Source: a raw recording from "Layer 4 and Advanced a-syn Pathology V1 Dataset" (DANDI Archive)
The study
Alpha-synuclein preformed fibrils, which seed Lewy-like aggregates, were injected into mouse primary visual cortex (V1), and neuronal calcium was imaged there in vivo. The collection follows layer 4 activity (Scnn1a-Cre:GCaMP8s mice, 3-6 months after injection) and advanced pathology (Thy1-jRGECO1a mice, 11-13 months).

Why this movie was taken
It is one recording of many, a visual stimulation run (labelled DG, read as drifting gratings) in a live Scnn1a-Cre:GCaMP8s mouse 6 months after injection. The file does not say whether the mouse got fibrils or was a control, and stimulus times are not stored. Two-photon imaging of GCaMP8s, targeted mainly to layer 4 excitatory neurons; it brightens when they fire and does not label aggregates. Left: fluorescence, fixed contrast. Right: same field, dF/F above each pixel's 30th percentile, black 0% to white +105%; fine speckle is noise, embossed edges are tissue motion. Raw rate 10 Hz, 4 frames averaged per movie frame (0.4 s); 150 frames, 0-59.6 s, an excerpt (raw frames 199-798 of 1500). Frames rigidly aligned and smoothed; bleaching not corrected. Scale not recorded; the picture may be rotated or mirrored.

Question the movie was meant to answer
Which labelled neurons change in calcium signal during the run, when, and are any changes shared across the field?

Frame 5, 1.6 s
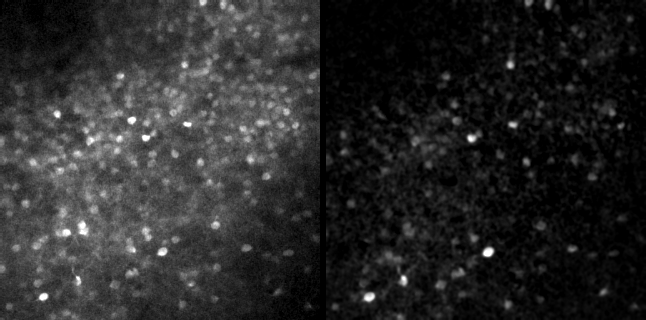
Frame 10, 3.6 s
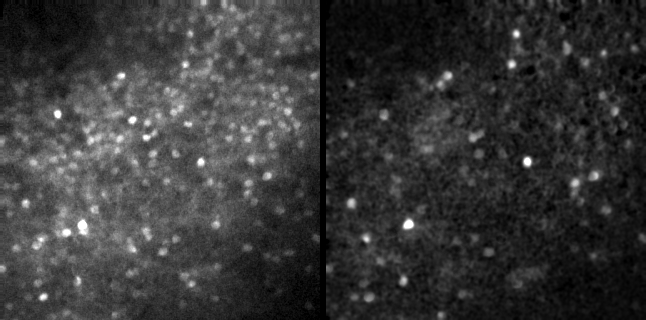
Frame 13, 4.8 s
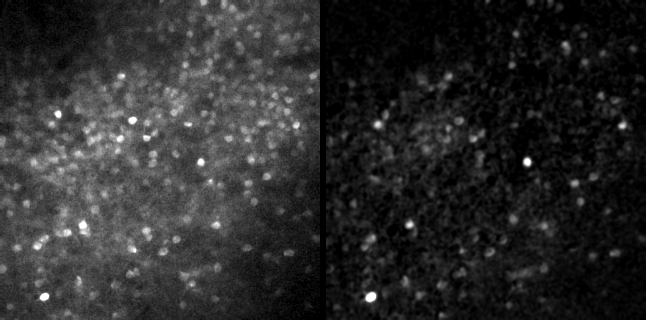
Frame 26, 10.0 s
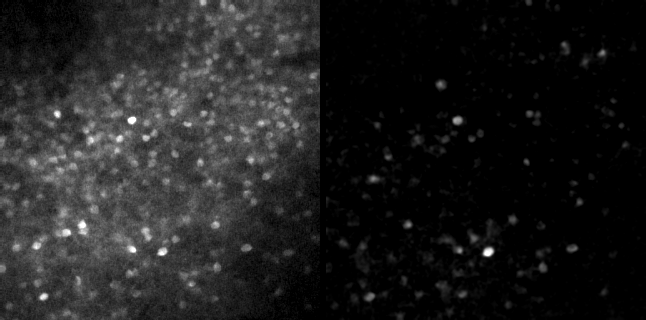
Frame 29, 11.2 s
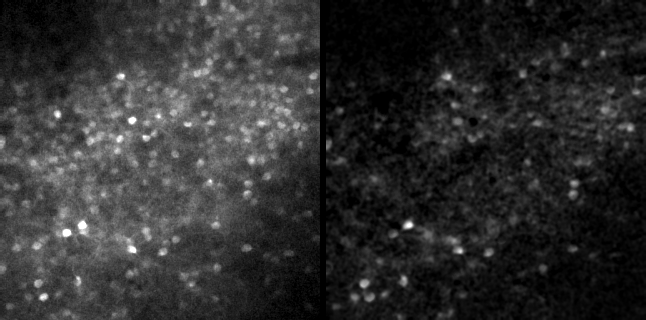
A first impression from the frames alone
One neuron shifts from bursting on every cycle to every second cycle, then falls silent for six cycles. Bursts come at about 1.2, 5.6, 9.6 and 13.2 s, then 20.8, 28.8 and 52.8 s, so the spacing goes from about 4 to 8 to 24 s while staying near multiples of 4 s. A direction-tuned cell shown changing gratings should not respond on four successive cycles, and the 20.8/52.8 s pair fits a 32 s repeat while the missing bursts near 33-45 s do not. Possible readings are early broad responsiveness that adapts, a change of arousal state, or firing to something common to each trial (such as stimulus offset) whose success rate falls.

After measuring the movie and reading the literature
"Silenced" visual neuron mostly keeps responding, weakly
A neuron in mouse visual cortex that seemed to drop out and fall silent actually brightened at the expected moment in 14 of 15 four-second cycles (the other is unclear), with responses that varied in size, as is common for visual neurons.

Tests of cause come first, because they could not be run: no stimulus times, running, pupil or treatment records exist. What follows concerns one cell in one 60 s excerpt.

The first reader saw a neuron burst on every 4 s cycle, then every second cycle, then fall silent. The bursts are real. The silence is not.

The cell is a compact soma at x=162, y=252. The seven large bursts appear at the reported frames, with dF/F to at least 1.15, clipped. Between them the cell still brightens. Of the seven cycles left unanswered in the reader's account, six show clear steps of 0.16-0.37 against frame noise of 0.05; the seventh, cycle 8, steps only 0.06 during a field-wide dip and is unresolved. So 14 of 15 cycles show the response. In those 14 the steepest rise falls at the same one or two frames of the 10-frame cycle.

Averaging the six weakest late cycles gives a soma-shaped patch, 41 units against a field SD of 4.9; shifting by 2 s gives a fall. The surround ring does not rise consistently. Amplitudes grade from 0.19 to 1.08 without an obvious gap, so a switch between bursting and silent states is not visible. The right panel hid small rises by subtracting a baseline and clipping negatives to black. Frame averaging cannot make this rhythm, and the measurements used the left panel.

The rhythm is shared by some cells: 13 of 239 ROIs lock to 4.0 s, against none or one at other periods, and 4 of 5 other movies show an excess. Eight ROIs in this movie step on most cycles with a large peak; so do 3, 1, 1, 0 and 0 in the others. I infer that 4 s is the grating cycle. Against this, the field's overall onset count has no 4 s peak and other6 shows no locking.

Early responses exceed later ones, but only after choosing windows (p=0.0019); corrected over all windows p=0.08, and cycles 7 and 13 are full size. This cell has the largest decline among 119 active ROIs, but it was selected for that. Stimulus identity with trial gain is the preferred, untested cause. It does not fit a fixed eight-direction order, because cycles eight apart disagree (r=-0.44). Adaptation and running gain, both known in V1, remain possible.

The nearest opened paper reports that about 90% of layer 4 cells respond to gratings, with the weakest stimulus giving about 24% of peak (PMC7092962). Weak responses between strong ones are therefore expected. No source paper was found, and nothing new remains beyond one untested example.

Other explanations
1. Complete silence for the later cycles: 4 of the 5 cycles between frames 73 and 133 show clear soma rises, so excluded as stated; a failure at cycle 8 alone remains possible (about 35%). Full silence about 2%.
2. Adaptation: for, cycles 0-3 exceed 8-12 and this cell has the largest decline index of 119 active ROIs (but it was picked for declining); against, full recovery at cycles 7 and 13, trend p=0.16, scan-corrected p=0.08, median active cell unchanged (-0.002). About 15% as main cause of the amplitude pattern.
3. Arousal or running gain: no records. Amplitude against population mean rho 0.44 (p=0.10), onset counts 0.15, frame change -0.08. About 15% as main cause.
4. Motion, focus or neuropil: the ring and the dim neighbour do not show the consistent positive steps; nearby spots at (146,230) and (133,272) do rise in the average map, (133,272) by 7-18 units in 5 of 6 cycles and (146,230) erratically, against 37-60 in 5 of 6 for the target. About 2% for the rises; a field dip probably obscures cycle 8.
5. Display threshold as source of the reported silence: the right panel subtracts a 30th percentile and clips negatives to black, so rises of 0.1-0.2 look dark beside saturated bursts. About 95%.

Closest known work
Nearest: PMC7092962 (opened in passages), gratings at different depths in mouse V1. Same: about 90% of layer 4 cells respond, and the weakest stimulus drives about 24% of peak in the average tuning fit, consistent with small responses between large ones. Differs: averages over repeats, no fibrils, no single-cell cycle sequence. Nothing is left as new beyond one untested example.
PMC6971207 (opened in passages): layer 4 (Scnn1a-Cre) responses adapt within a session; differs: one repeated phase-reversing stimulus; here responses recover within a minute.
PMC8873261 (opened in passages): layer 2/3 pyramidal cells depress or sensitise over seconds and running raises gain; differs: layer and 10 s stimulus.
PMC5030095 (opened in passages): running modulates layer 2/3 and 4 cells; differs: running measured.
PMC8643497 (opened in passages): cortical calcium imaging in a synuclein seeding model; the passages searched show no grating data.
PMC8397750 (abstract only): V1 responses vary in gain across trials and weeks.

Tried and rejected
An earlier wording, 'responds on all 15 cycles', was narrowed: cycle 8 steps only 0.06 (about one frame-noise SD) during a field dip. Population similarity to recover stimulus order: weak, not used. Matching the field to two other movies of the same mouse: no reliable alignment. Covariates: none significantly related to amplitude. Field onset counts: no 4 s peak. The negative in other6 does not prove absence of stimulation; much of its mean image is dim.
Processing: four-frame averaging and the percentile baseline cannot create a 10-frame rhythm confined to some somata, and the measures use the left panel, not the baseline-subtracted one. Clipping flattens large peaks. The 60 s excerpt of a 150 s run limits n to 15 cycles and hides any earlier or later course.

